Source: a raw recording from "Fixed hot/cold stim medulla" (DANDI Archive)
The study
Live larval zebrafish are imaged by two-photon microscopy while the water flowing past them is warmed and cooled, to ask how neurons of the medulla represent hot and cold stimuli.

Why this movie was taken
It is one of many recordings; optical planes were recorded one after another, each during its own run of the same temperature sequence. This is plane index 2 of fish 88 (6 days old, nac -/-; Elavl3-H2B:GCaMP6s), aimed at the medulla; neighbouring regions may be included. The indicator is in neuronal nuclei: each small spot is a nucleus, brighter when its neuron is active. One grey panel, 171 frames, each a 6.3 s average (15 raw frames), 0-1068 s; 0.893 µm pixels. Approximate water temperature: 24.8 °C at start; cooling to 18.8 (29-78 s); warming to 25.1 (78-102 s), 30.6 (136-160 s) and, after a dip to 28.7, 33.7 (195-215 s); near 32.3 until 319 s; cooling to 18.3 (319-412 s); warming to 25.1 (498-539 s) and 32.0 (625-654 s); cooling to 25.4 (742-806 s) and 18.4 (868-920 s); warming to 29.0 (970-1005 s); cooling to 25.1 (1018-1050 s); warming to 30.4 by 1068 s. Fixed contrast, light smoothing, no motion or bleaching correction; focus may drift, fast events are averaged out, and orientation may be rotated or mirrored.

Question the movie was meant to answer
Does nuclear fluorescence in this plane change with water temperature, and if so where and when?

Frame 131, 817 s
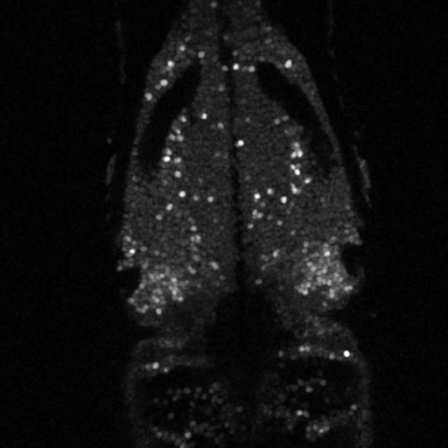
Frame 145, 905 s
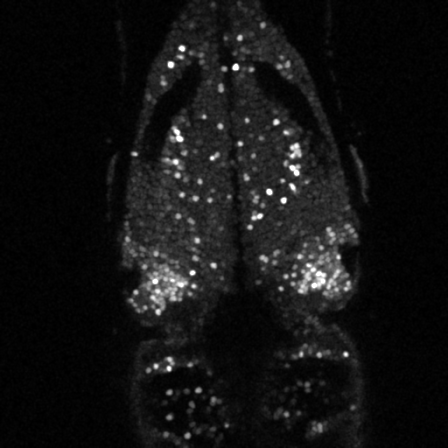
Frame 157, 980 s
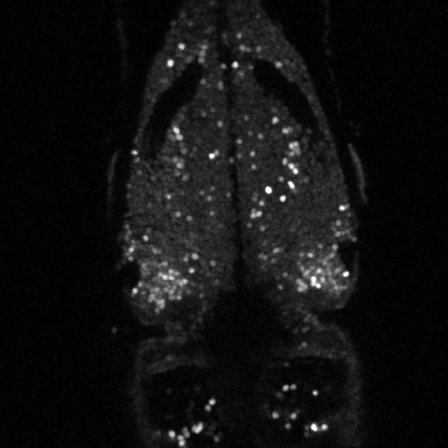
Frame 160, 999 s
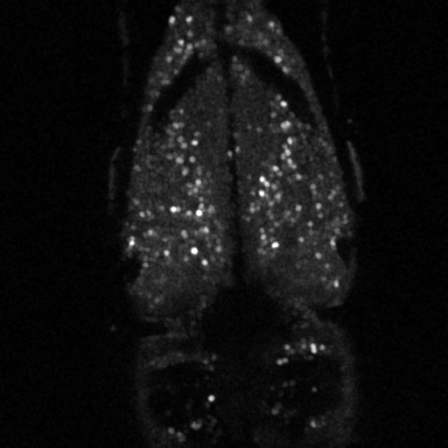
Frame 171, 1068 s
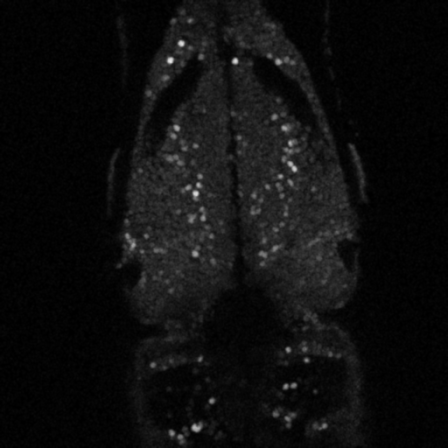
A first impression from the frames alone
The cold population depends on thermal history, and cooling rate alone does not explain it. The patches are clearly active near 25.4 °C after a long cooling (810-823 s), nearly quiet near 25 °C after warming from cold (528 s), and hardly respond when the last cooling brings the water from 29.0 to 25.1 °C (1018-1050 s). From the listed temperatures, the mean rate of the last cooling (about 0.12 °C/s) is at least as fast as that of the third (about 0.10 °C/s) and both end near 25 °C. Neither absolute temperature nor mean rate therefore predicts the response. Time spent falling, total drop, preceding long heat versus preceding cold, or lingering warming-evoked inhibition could set it. The optical plane differs between 817 and 1037 s, so missed cells are a real alternative for the last cooling. The contrast between 528 and 817 s also spans different planes.

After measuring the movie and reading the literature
Hindbrain cold cells may respond to recent warmth
In one recording from one zebrafish larva, two patches of hindbrain nuclei were brighter near 25 °C when the water had come down from a long warm spell than when it had come up from cold, but the picture also shifted in depth with temperature, so the cells' apparent silence in the last short cooling is untested there.

Two clusters of nuclei beside the notches of this hindbrain plane light up whenever the water becomes cold. The reader noticed activity near 25 °C after cooling from 32 °C, little near 25 °C after warming from cold, and little again in the last short cooling. Patch brightness agrees: 36/43 at 817 s, 18/19 at 540 s, 20-22/21-22 at 1037-1049 s.

The key test of the last cooling cannot be made in this fish. Temperature moves the brain through the focal plane, and no motion correction was applied. The last-cooling frames sit at a depth never seen while these cells are active (best similarity 0.90-0.93). That shift alone could produce the silence, and the 528 s frame is off depth too.

A narrower claim survives in this one recording. At nearly matched depth, about 47 of 56 nuclei are brighter at 798 s (26.3 °C, cooling) than at 94 s (23.1 °C, warming), about 51 of 56 at 861 s than at 101 s, and 50-54 of 56 at 854-867 s than at the start; control nuclei change by 1.02-1.09. The 56 were picked during the third cooling, which favours it, but whole patches and pixels chosen from the second cooling agree. The direction test is not clear in either of the two other planes of the same fish (0 of 2). At fixed depth, activity like that of the first cooling appears about 4 °C warmer in the second cooling in 3 of 3 planes, but not consistently in the third cooling of plane 6, where brightness largely follows depth.

Across fish the evidence is thin. Fish 72, at matched depth, shows the third cooling above the last by 1.12, but its last-cooling frames were 1 °C warmer and its preceding hot hold was just as bright. Fish 85 contradicts the last-cooling difference (64 against 63) and fish 71 is not a clean test.

A drop below a 70-100 s running mean fits the main plane best (R2 0.95, against 0.63 for level and 0.78 for rate). Since focus follows a similar time course, this is support rather than proof, and the model overpredicts several responses.

Could processing have made it? There is no projection. Averaging over 6.3 s blurs up to about 2 °C during fast warming, and temperatures are interpolated from the caption; the 94/798 s pair differs by 3 °C in the opposite sense, so blurring is unlikely to reverse it. Focus is the real danger, including tilt that one depth index misses.

So history dependence is likely here; its cause (adaptation, warming-cancelled rate coding or inhibition) is untested. The nearest opened precedent is adapting, rate-sensitive cold coding in fly neurons; the closest zebrafish papers could not be read.

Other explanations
1. FOCUS, last cooling in fish 88: sufficient on its own to explain the silence, because no depth overlap exists. 0.6 that it contributes. Fish 72 suggests it is not the whole story, but weakly.

2. RESIDUAL FOCUS OR TILT in the matched pairs. The index is one-dimensional, control nuclei lie in another region, and brightness follows depth strongly in plane 6. Against: control nuclei x1.02-1.09, and 94/798 s match at z 0.99/0.97, 25/867 s at 0.64/0.64. 0.2 as the main cause.

3. ABSOLUTE TEMPERATURE with sensor lag or slow calcium decay. Either should make warming brighter than cooling; the reverse is seen in the main plane, though plane 6 and 15 frames at 94 s are somewhat brighter. Level R2 0.39-0.63. 0.1.

4. COOLING RATE. Leaky integration without cancellation predicts 0.8-3.4 in the last cooling, where about 0.1 is observed, but that test is out of plane in fish 88; in fish 72 it predicts 0.83 and about 0 is seen. A rate code cancelled by warming is not separated from adaptation. 0.3.

5. WARMING-EVOKED INHIBITION. Left patch 16 at 101 s against 21 at 25 s; right 21 against 22. Not separated. 0.2.

6. BLEACHING or display scaling: flat control, and the fourth cooling recovers. Below 0.03.
Rivals can act together, so these do not sum to one.

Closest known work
Nearest opened: PMC10572325. Drosophila larval class III cold neurons code both the rate of the temperature drop and steady cold, with frequency adaptation at steady temperature, and are silent on the way back. Same: phasic-tonic, direction-dependent cold coding. Differs: primary sensory neurons of a fly, noxious cold. Left as new: the same kind of behaviour in a bilateral patch of zebrafish hindbrain nuclei, and an apparent shift of the operating temperature of about 4 °C after long heat, in one fish.
PMC4851551 (opened): fly cool cells rise on cooling and fall on warming at 14-20 °C; no history protocol in the passages read.
PMC13171105 (opened): mouse cold-selective lamina I projection neurons; says Trpm8 afferents are likely to have adapted at a steady 25 °C.
PMC13121368 (opened): cites Palieri 2024 on homeostatic temperature navigation in larval zebrafish; PMC10849091 itself not readable.
PMC10641456 (opened): fly larval thermosensors; no passage matched my words.
Haesemeyer's zebrafish heat-circuit work is a lead from memory; the id tried (PMC5985529) was not in the collection.

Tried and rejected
First multi-movie analysis gave no output; rerun at lower resolution. A nucleus script failed on a software argument; rewritten. Tracking the 56 nuclei into 1037-1049 s was rejected as evidence: match 0.76-0.79, shifts inconsistent and partly at the search limit. Depth-matched direction test in planes 6 and 15: not clear in either. At fixed depth z 0.6 in the main plane, first warming at 21.7 °C (74) is about as bright as cooling 3 at 25.5 °C (70), so direction shifts the operating point and does not switch the cells off. The 867 s frame may include the start of the fourth cooling; the 854 and 861 s frames do not.

